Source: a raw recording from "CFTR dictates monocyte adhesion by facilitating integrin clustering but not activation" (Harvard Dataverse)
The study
The authors examine how loss of CFTR function, as in cystic fibrosis, affects monocyte adhesion and the integrins that mediate it. The archive holds flow-chamber recordings from three experiment days, with or without the chemokine CCL2 and with 0, 10 or 50 µM CFTR inhibitor.

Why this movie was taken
It is one field of many, recorded on 2022-09-14 to compare monocyte behaviour under flow between conditions. Here CCL2 is present and cells were treated with 50 µM CFTR inhibitor (compound and timing not recorded). The paper describes a chamber coated with P-selectin and ICAM-1. Monocyte source is not recorded for this assay. 'Rolling' names the assay, not each cell's behaviour. Greyscale is transmitted light with DIC-like relief; integrins are not labelled. Dark bands at top or bottom appear to be channel walls. Flow is inferred to run right to left; shear stress and time since perfusion began are unknown. No addition during the movie is recorded. There are 200 frames, 0.3 s apart (every third raw frame), 0 to 59.7 s, 512 x 512 px, about 0.97 µm per pixel (inferred), with fixed contrast and no registration or shading correction.

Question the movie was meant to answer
With CCL2 and CFTR inhibitor present, how do monocytes move along, or attach to, the coated surface under flow?

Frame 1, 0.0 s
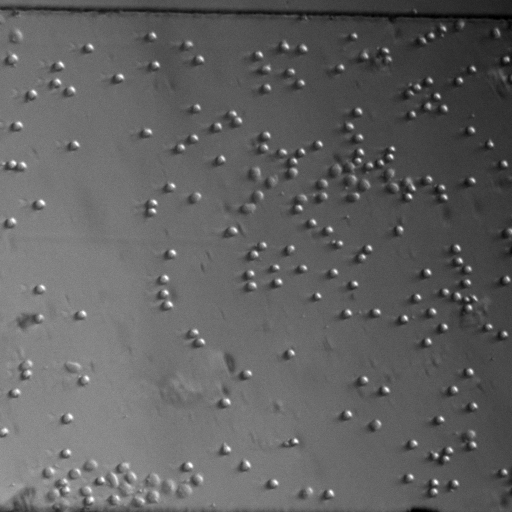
Monocytes are being carried over a chamber floor that stands in for inflamed endothelium, coated, according to the paper, with P-selectin and ICAM-1. In such systems PSGL-1 on the monocyte's microvilli forms short-lived bonds with P-selectin, and the cell rolls as bonds break at its rear and form at its front. CCL2, acting through CCR2, normally triggers inside-out signalling that shifts β2 integrins such as LFA-1 and Mac-1 toward high affinity for ICAM-1, so rolling cells stop and may then spread. The experiment asks whether blocking CFTR changes that sequence; without a control here, this field alone cannot say.

Well over a hundred monocytes are already at or near the surface, so capture began before the recording. Most are compact, round and strongly refractile, as expected of cells that are rolling or have only recently stopped. A minority, grouped mid-channel and beside the lower wall, are broader, flatter and low in relief, and have probably spread, which would imply firm integrin adhesion. Their grouping could reflect uneven coating, slower flow near the wall, or bound cells helping to catch others. One frame cannot separate rolling from arrest; displacement along the inferred right-to-left flow will.

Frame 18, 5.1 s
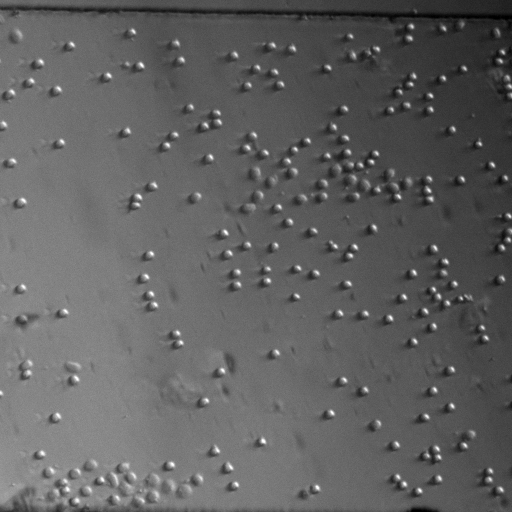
Most of the monocytes are rolling, held to the floor by adhesive bonds while the flow pushes them. Compact, round cells across the channel moved steadily from right to left by roughly 7 to 26 µm in 5 s, about 1.5 to 5 µm/s. Free cells near the surface would normally travel much faster, so bonds must be braking these, most likely PSGL-1 on P-selectin. Neighbours differ in speed, probably because their bond numbers vary. Others entered from upstream, so rolling cells are still being supplied.

The broad, low-relief cells mid-channel and beside the lower wall held their positions, supporting firm, probably integrin-mediated, arrest. A few compact cells among the lower group also stayed put, so a round shape does not always mean rolling. Round cells moved past the arrested mid-channel cells, and none clearly flattened. CCL2 has therefore not stopped most cells here, but whether CFTR inhibition is responsible needs the controls.

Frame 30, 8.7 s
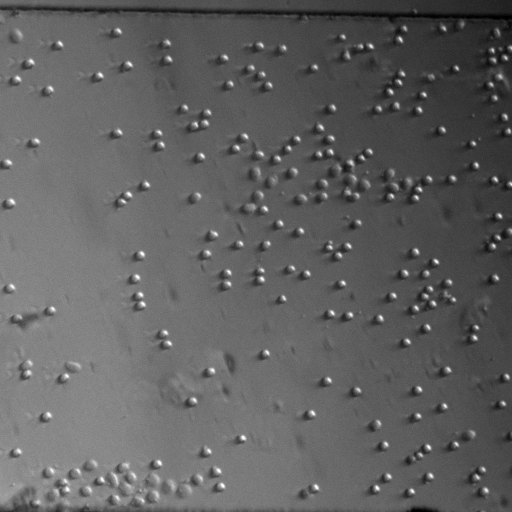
The monocytes remain mostly in slow, sustained rolling. Over these 3.6 s compact cells across the channel travelled roughly 5 to 23 µm, about 1.5 to 6 µm/s, and a file of four downstream cells advanced nearly together. Such steady progress suggests each cell holds several short-lived bonds, probably PSGL-1 on P-selectin, so losing one barely changes its speed.

Mid-channel, rollers met the flattened, arrested monocytes, and most kept moving. One crept beside a spread cell and then appears to have skipped ahead, perhaps as a brief hold by the floor or the neighbour gave way. This gives no support, so far, to bound cells capturing passers-by.

The spread cells stayed in place, as did several rounder ones, including a pair far downstream, consistent with stronger, probably integrin-mediated, attachment. No roller clearly stopped and spread, but a few seconds is short for spreading, so failed integrin activation cannot be inferred.

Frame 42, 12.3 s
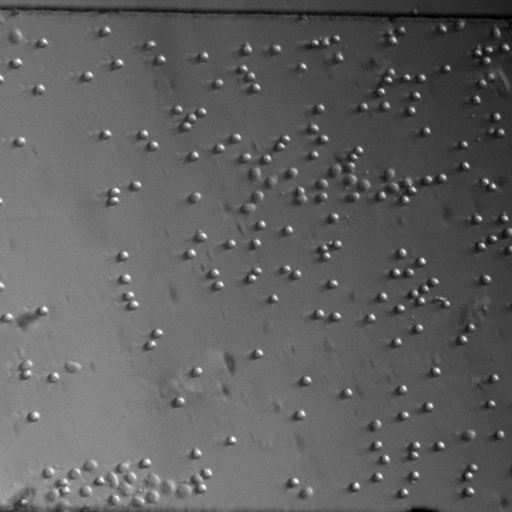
Most monocytes keep rolling at the earlier pace, about 2 to 5 µm/s, but mid-channel the arrested cells are now seen influencing rollers. One compact cell crept along beside the spread group, then jumped nearly 30 µm downstream within about 0.6 s, and slowed again on reaching the next spread monocyte, where it now rests against or partly over it. Its bonds probably all failed briefly, and new ones, either to the floor or to the neighbour, braked it. In other leukocytes, L-selectin binding PSGL-1 on an attached cell supports such cell-to-cell tethering. This gives the first tentative support here for the capture idea I doubted at 8.7 s.

The hold can also be brief: another roller stayed against a spread cell for about 3 s, then was gone from its side, probably released into faster flow. The spread monocytes themselves did not shift, consistent with firm integrin attachment, and no roller clearly flattened.

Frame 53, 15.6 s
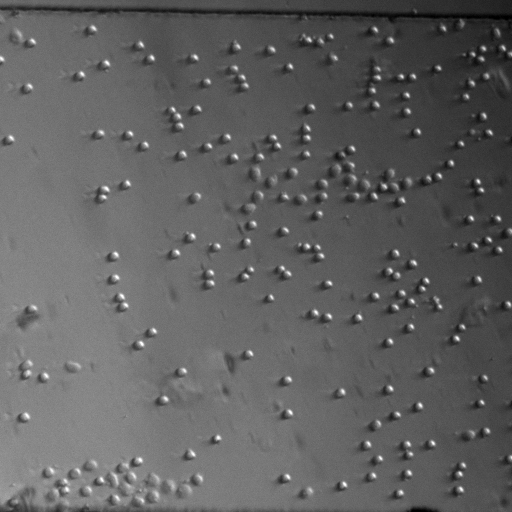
The monocyte that had jumped onto a spread neighbour was not captured for good. It passed over or around that cell and rolled off its downstream side, covering about 17 µm in 3.3 s, or roughly 5 µm/s. Its bonds at that contact were evidently weak enough to turn over under flow, and new ones to the floor, probably PSGL-1 on P-selectin, now brake it. Contact with an arrested cell can therefore brake a roller without arresting it, so the capture idea from 12.3 s stands only in this transient form.

Elsewhere compact monocytes still roll at about 1 to 5 µm/s. Just upstream of the spread group, a roller closed on a round cell that has not moved since the recording began; that cell belongs to the attached minority and is not a roller that has paused. Two compact cells left the upstream edge of the lower group, which gained no obvious members. The spread monocytes held their places and no roller flattened, so firm, probably integrin-mediated, arrest remains confined to a minority.

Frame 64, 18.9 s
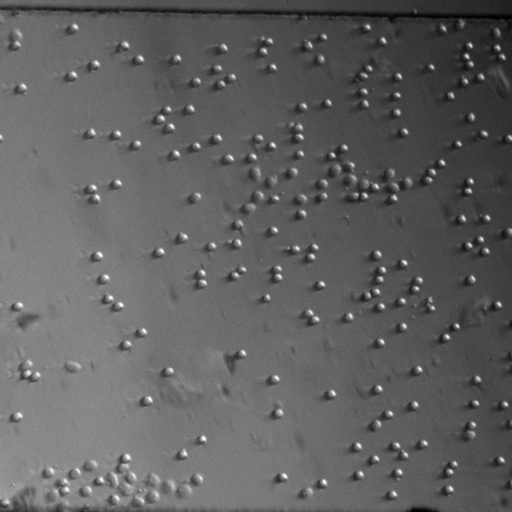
Rolling continues at the edges of the arrested population, and the monocytes there are beginning to queue. Just upstream of the mid-channel spread group, a roller has closed to touching a round cell and shifted slightly sideways. The round cell at the head of this queue has kept its place since the first frame. It stood there before any neighbour touched it, so bonds of its own, perhaps integrin–ICAM-1, hold it better than obstruction would. It has stayed round throughout, so a monocyte can be firmly attached here without being visibly flattened.

Other compact cells advanced about 3 to 19 µm in 3.3 s, or roughly 1 to 6 µm/s, still consistent with selectin-supported rolling. Several reached attached cells, including one at the far downstream end and one mid-channel; whether these contacts last is not yet known. One cell moved along the lower group's edge without stopping. The spread monocytes and a few isolated rounder cells held firm, and no roller visibly flattened.

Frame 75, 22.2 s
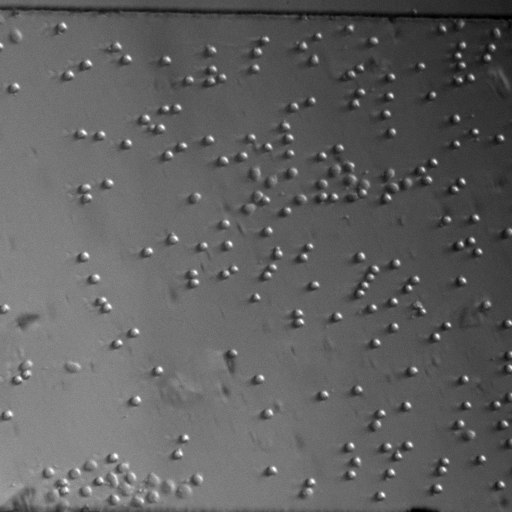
Contacts with arrested monocytes are mostly proving temporary. The roller beside the attached cell at the far downstream end moved on, as did several others touching attached cells, leaving those cells in place. Within the mid-channel spread group, one compact monocyte passed over or around a flattened neighbour, advanced about 23 µm in 1.2 s, then slowed near the next attached cell. Another crept around a spread cell's edge. Most likely, bonds fail as a cell clears its neighbour, flow carries it forward, and new bonds brake it.

The queue also loosened: the follower rolled sideways past the leader, which kept the place it has held since the recording began. Flow there is therefore strong enough to carry a neighbour past, and the leader's hold is its own, perhaps through integrin–ICAM-1. It remains round. Elsewhere, rolling continued at about 1 to 6 µm/s, with no clear new spreading.

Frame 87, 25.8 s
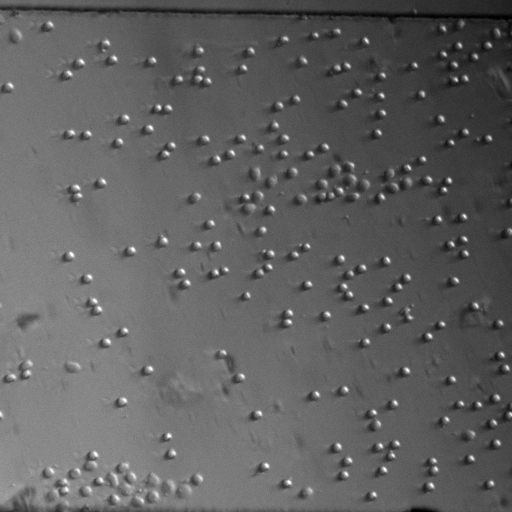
The monocytes are still rolling at about 1 to 5 µm/s, and one may be turning as it goes. An upstream cell shows a small surface bump that was hidden at first, came into view at its flank and then reached its downstream side as the cell advanced. That is what a turning surface would produce, with new microvilli brought to the floor while rear bonds break, but a single bump that flow can also pull on is limited evidence.

The round leader upstream of the mid-channel spread group has not moved in 26 s, while its follower and another roller have gone past. Holding in open flow for that long favours bonds of its own, possibly integrin–ICAM-1. Inside the group, one compact monocyte moved about 22 µm past an attached neighbour, while the two just downstream of it barely advanced.

Other rollers left spread neighbours behind, including one near the lower wall. A chain of touching rollers bent and partly separated as one overtook another, so their mutual contacts are weak. No cell clearly spread.

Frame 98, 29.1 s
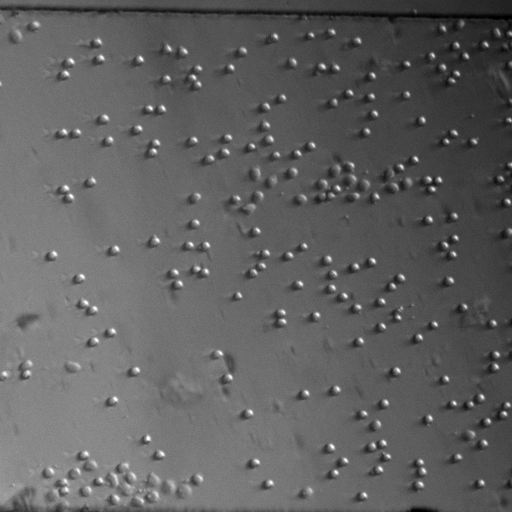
The clearest event is a monocyte losing its hold after meeting an arrested cell. Just downstream of the mid-channel spread group, one roller reached a flattened monocyte, lingered at its side for a little over a second, then was gone within about 0.3 s, leaving the flattened cell in place. Its few bonds, to floor or neighbour, probably failed together and it was swept into faster flow. This again shows brief braking rather than capture.

Rollers also pass one another: the rear cell of a close pair advanced about 27 µm and overtook its partner, which moved about 9 µm.

The round leader upstream of the group has kept its place for all 29 s of the recording, while two rollers have closed up beside it. Such persistence fits firm, possibly integrin–ICAM-1, adhesion without visible spreading, so arrest and flattening appear separable here. Other compact monocytes still roll at about 1 to 5 µm/s, and none clearly flattened.

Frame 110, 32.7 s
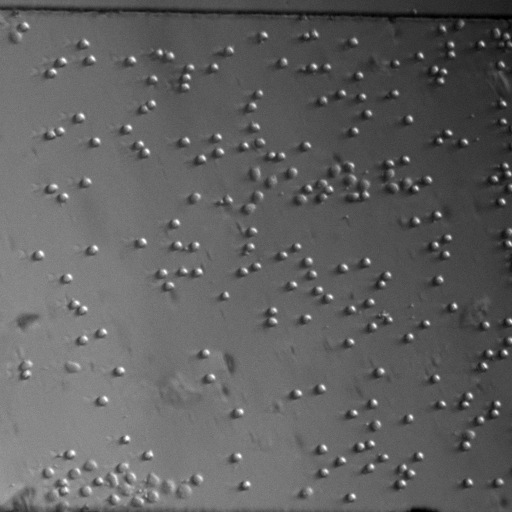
One monocyte briefly lost and regained its hold on open floor, well away from the spread group. In the lower, upstream part of the channel it moved roughly 20 µm in about 0.3 s, crept for nearly 3 s, then sped up again. Its few bonds, probably PSGL-1 on P-selectin, likely failed together before new ones braked it. Such skips therefore need no arrested neighbour, although contact may still favour them elsewhere.

Nearby, another roller passed a spread cell at about 4 to 5 µm/s without pausing, so contact does not always brake. Most compact cells still advance at about 1 to 6 µm/s.

The three round cells clustered upstream of the mid-channel group met the same flow with different results. One vanished within 0.3 s at about 31 s, probably released into the stream, and another slipped to a flattened neighbour's edge. The leader stayed, and the cell there now lies within a fraction of a micrometre of where it stood before, so it is almost certainly the same, firmly attached cell. Spread cells and the far-downstream pair held, and no roller clearly flattened.

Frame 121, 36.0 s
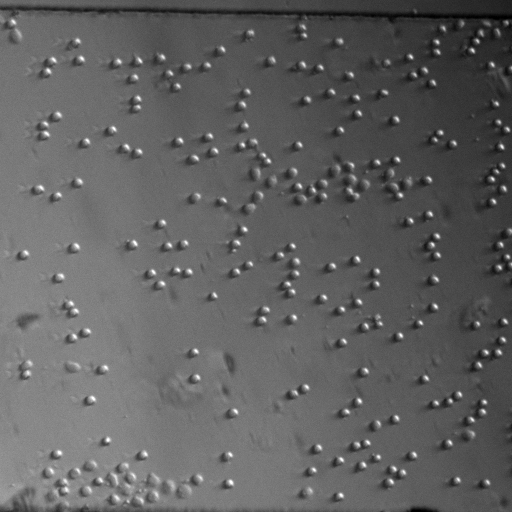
The monocytes still move mainly by bond-limited rolling, and one skip in open floor downstream of centre shows the floor alone can brake a cell. That round monocyte jumped about 12 µm within 0.6 s, then slowed to about 5 µm/s before reaching its neighbour. Its few bonds, probably PSGL-1 on P-selectin, likely failed together and then re-formed with the floor.

Contact between rollers barely restrains them: a touching trio near the upper wall broke apart as its members advanced about 4, 9 and 18 µm.

In the mid-channel spread group, compact cells slipped past flattened ones, and one slid around two spread neighbours. Elsewhere, a roller touching an isolated spread cell left it at about 5 µm/s. The round leader has now held for the whole 36 s, which supports firm adhesion without visible flattening. Spread cells held, and no roller clearly flattened.

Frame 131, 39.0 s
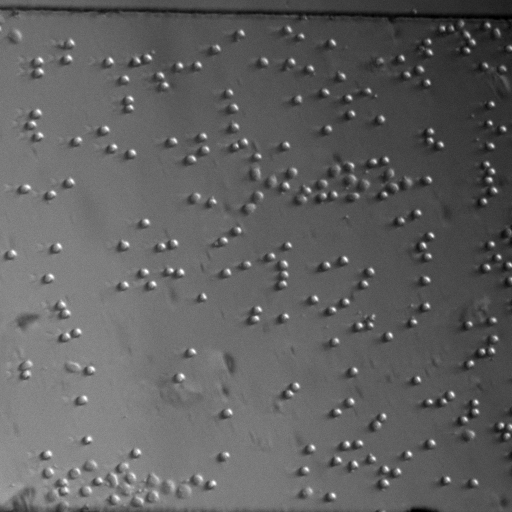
One monocyte probably lost all its bonds, was carried by the stream and was caught again. A round cell vanished from a column of rollers near the middle of the channel at 36.3 s, and at 36.6 s another lay about 140 µm downstream on nearly the same flow path. It braked within about a second and then rolled at about 4 µm/s. If they are the same cell, it travelled at roughly 470 µm/s, about a hundred times rolling speed, which shows how strongly bonds hold back the others; a separate cell landing from the stream remains possible. The other monocytes keep rolling at about 1 to 6 µm/s.

A roller just downstream of the spread group carries a small surface bump that shifted from its flank to its downstream side as it advanced about 12 µm. It stayed at the cell's rim throughout, so flow drawing an attached body forward explains it as well as turning does.

A trio far downstream rearranged as its members moved about 7, 13 and 19 µm, again showing weak mutual contact. The round leader, the far-downstream pair and the spread monocytes held, consistent with firm, probably integrin-mediated, adhesion. No roller clearly flattened.

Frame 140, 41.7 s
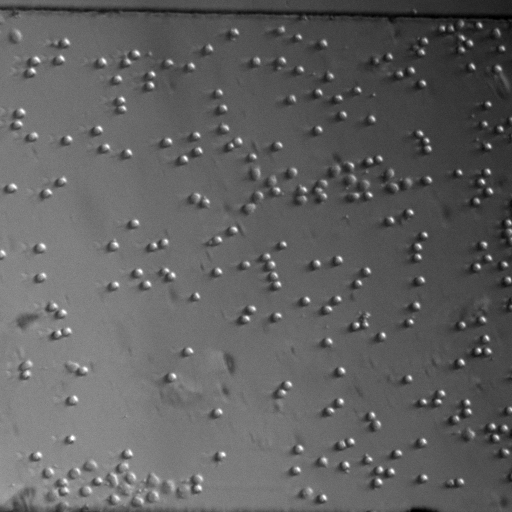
One monocyte used its turning-over bonds to climb past an attached cell without being caught. In the lower upstream part of the channel, a compact roller touching a low-relief cell moved from its upstream to its downstream side, advancing about 10 µm in 2.7 s, or 4 µm/s, while the attached cell stayed put. That is ordinary rolling speed, with no skip, so contact neither braked nor released this roller noticeably. The same happened in the mid-channel group, where another compact cell moved about 14 µm around an attached neighbour.

Upstream of that group, one cell appears to have left a file of five and moved about 27 µm while the others moved 4 to 7 µm, probably because it held fewer P-selectin bonds. Most others advanced at about 1 to 5 µm/s. The round leader has now held for over 40 s, favouring firm, perhaps integrin-mediated, adhesion. The spread monocytes also held, and no roller clearly flattened.

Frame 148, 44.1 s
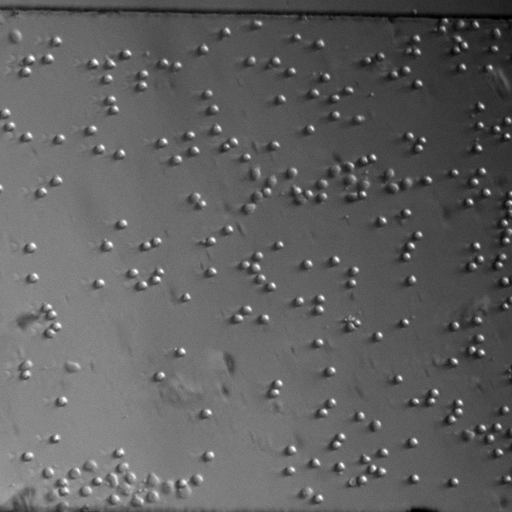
Most monocytes continue bond-limited rolling at about 1 to 6 µm/s, and one small cell tows cargo that flow can throw forward. Upstream of centre, a clump of small refractile bodies is fixed to a small round cell that travels just behind a larger roller. Between 42.3 and 42.9 s the clump swung forward from its carrier's flank and came to lie along the larger roller, while the carrier advanced only about 3 µm. A half turn by rolling would need roughly 10 µm or more, so flow probably swept the clump over. The bodies may be platelets, which can bind monocyte PSGL-1 through P-selectin, or fragments of a dying cell; without labels I cannot tell.

Far downstream, a roller resting against an isolated spread monocyte was gone within about a second, leaving that cell in place. At the lower group, another roller moved roughly 16 µm onto a flattened neighbour, while its former partner stayed put. Contact again gives only variable braking.

The round leader and the spread monocytes held, consistent with firm, probably integrin-mediated, adhesion. No roller clearly flattened.

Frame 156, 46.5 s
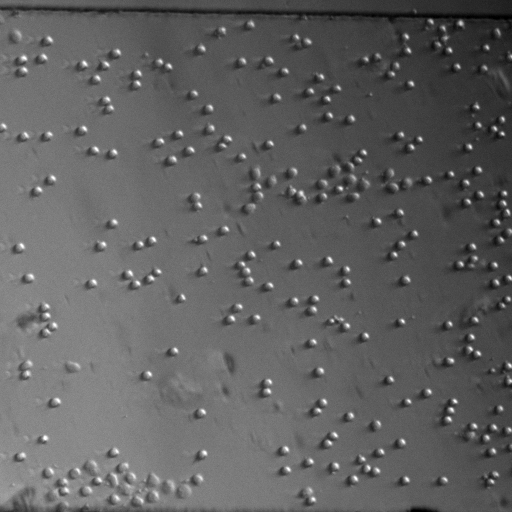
The monocytes' hold remains reversible even for cells that seemed steady. In the lower, upstream part of the channel, one of two touching rollers barely moved for about 1.5 s, then vanished within 0.6 s while its partner kept creeping forward. Its bonds, probably PSGL-1 on P-selectin, likely failed together and released it into the stream; no clear recapture is visible. The roller that had reached a flattened monocyte in the lower group is also gone, leaving that cell in place, so the contact seen at 44.1 s was not capture.

The small cell that carries the clump has overtaken the larger roller, passing from its upstream to its downstream side within about 0.6 s near 44.7 s. The clump now trails behind it as a short chain lying between the two cells. Its few bonds to the floor probably failed and flow flipped it forward around the clump and its neighbour, after which it was braked again.

The round leader and the spread monocytes held, consistent with firm, probably integrin-mediated, adhesion. Most others still roll at about 1 to 6 µm/s, and none clearly flattened.

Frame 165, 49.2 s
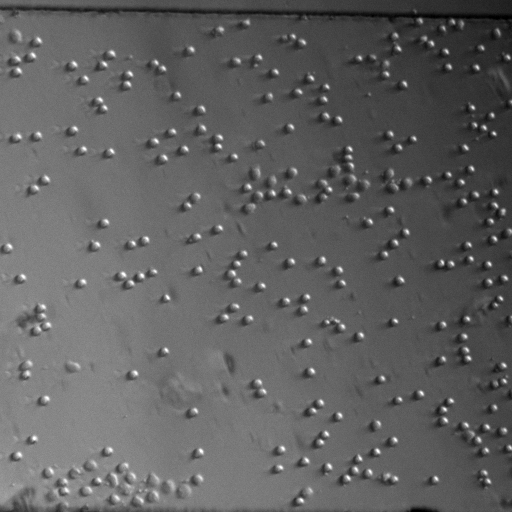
Monocytes leaving arrested neighbours in the mid-channel group are slipping and re-braking. One compact cell pressed against a spread monocyte cleared it with a jump of about 17 µm in 0.3 s, then slowed to about 4 µm/s beside the next attached cells. Its few bonds probably failed as it cleared the obstacle, and new ones, to floor or neighbour, restored the drag. Neighbours did not share this: another compact cell covered about 11 µm in 2.7 s without a jump, and one nearby crept at about 2 µm/s.

Elsewhere contact restrained rollers little. Just downstream of the group, one member of a touching pair moved about 12 µm while its partner stayed put, showing that cell to be attached. Near the lower wall, a compact roller likewise left a stationary low-relief cell behind.

On the flank of the group facing the upper wall, two rollers have stacked against a stationary cell; whether they stay is unknown. The round leader and the spread monocytes held, consistent with firm, probably integrin-mediated, adhesion. Most others roll at about 1 to 6 µm/s, and none clearly flattened.

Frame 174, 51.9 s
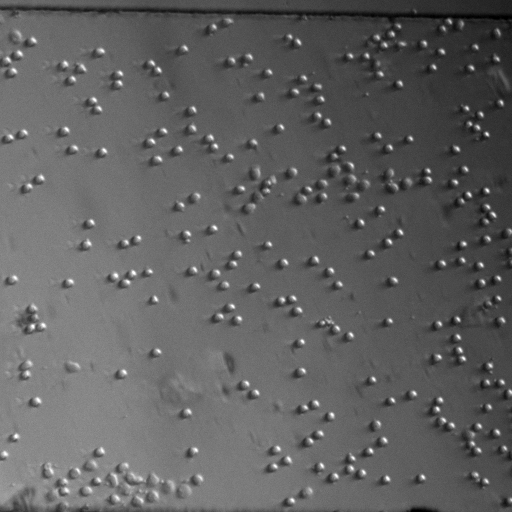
The monocytes' contacts with arrested cells are again giving way, so the stack seen at 49.2 s was not capture. Its two rollers moved on by about 7 and 14 µm, while the cell they had leaned on stayed. Further downstream in the mid-channel group, another compact cell slipped about 20 µm between spread neighbours. Weak contacts, or only a few P-selectin bonds to the floor, would explain this.

Speed differences also bring rollers together: near the upper wall, fast cells caught slower ones, forming a loose cluster on open floor. Downstream of centre, by contrast, a file of four broke up as its members advanced about 5 to 15 µm. Such clusters probably reflect differing bond numbers rather than adhesion between cells.

A roller drew up beside the round cell at the leader's position, which held, as did the spread monocytes, consistent with firm, probably integrin-mediated, adhesion. At the lower group's downstream edge, a second body now overlaps an attached cell; its origin is unclear. No roller clearly flattened.

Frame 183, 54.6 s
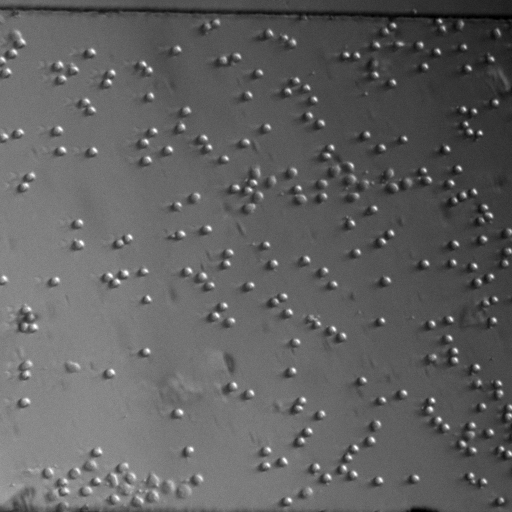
The carried clump shows how flow can flip a loosely held appendage over a monocyte. It trailed on the upstream side of its small carrier until 52.2 s, and by 52.5 s it lay on the downstream side, while the carrier advanced less than 1 µm. Rolling would need roughly 10 µm or more for that half turn, so the flip is poor evidence that the cell itself turns. In other rolling leukocytes a rear tether that breaks is thrown forward into a sling in under 0.1 s [PMC4928115]; the clump may likewise have lost a hold on the floor and been swept over. A bump on another roller also shifted from its flank to its downstream side, which either turning or flow could do.

In the mid-channel group, two touching compact cells left a flattened neighbour and moved about 15 and 17 µm to the next spread cells. The second body at the lower group's edge is gone, so that overlap was transient. The loose cluster near the upper wall thinned, again suggesting little cell-to-cell adhesion.

The round leader and the spread monocytes held, consistent with firm, probably integrin-mediated, adhesion. No roller clearly flattened.

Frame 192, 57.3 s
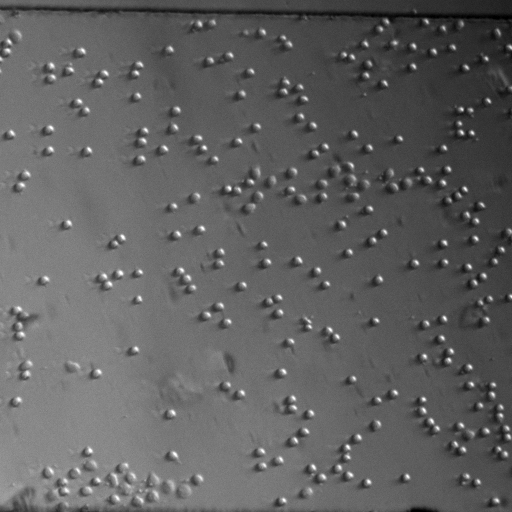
The monocytes are still rolling, and one hints at how bonds may brake them. Near the lower group, a compact cell moved about 16 µm, half of it in a single jump of about 8 µm within 0.3 s near 56 s. A small projection that stood at its flank before the jump has trailed on its upstream side since. This could be a membrane tether: in other rolling leukocytes, tethers at the rear carry load, and each one that breaks lets the cell jump forward [PMC4928115]. Attached debris drawn back by the move would look similar, and one projection is not proof.

Contacts with arrested cells remain temporary. Two compact cells moved about 8 and 10 µm off the downstream edge of the mid-channel group. Near the upper wall far downstream, another left a spread monocyte at about 5 µm/s. The carried clump now lies along its cell's flank, which adds little to the question of turning.

Rollers are approaching the round leader, which held along with the spread monocytes, consistent with firm, probably integrin-mediated, adhesion. No roller clearly flattened.

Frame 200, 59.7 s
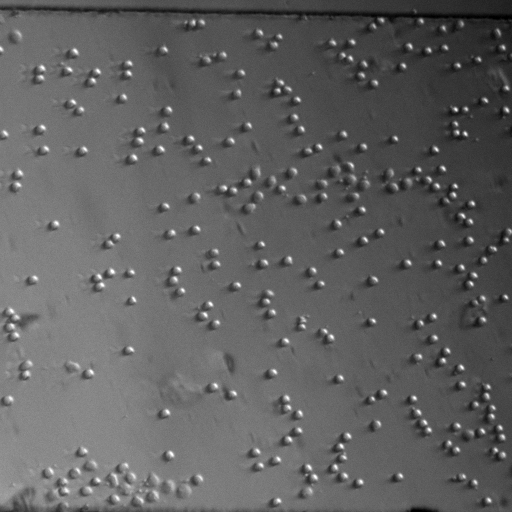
The monocytes end the minute mostly in bond-limited rolling at about 1 to 5 µm/s, with a firmly held minority. Supply from upstream has outrun loss: about a third more cells are rolling than at the start, at an unchanged typical speed near 2.6 µm/s, yet the attached cells still number about 50. More passing cells have therefore not brought more arrest. The cell whose projection suggested a membrane tether at 57.3 s slowed to about 1.5 µm/s, and the projection is no longer apparent. A tether that retracted or detached would fit, but so would debris lost or turned out of view, so that reading remains unproven.

In the mid-channel group, a compact cell moved about 9 µm away from a spread neighbour, while another roller drew up against the round leader without shifting it. That cell, the far-downstream pair and the spread monocytes held, consistent with firm, probably integrin-mediated, adhesion.

Across the recording, contact with arrested cells mostly produced brief braking, and no roller clearly flattened or stopped for good. Attached cells are present with CCL2 and inhibitor, but all that lasted were there from the start; whether CFTR inhibition limits arrest requires the controls.

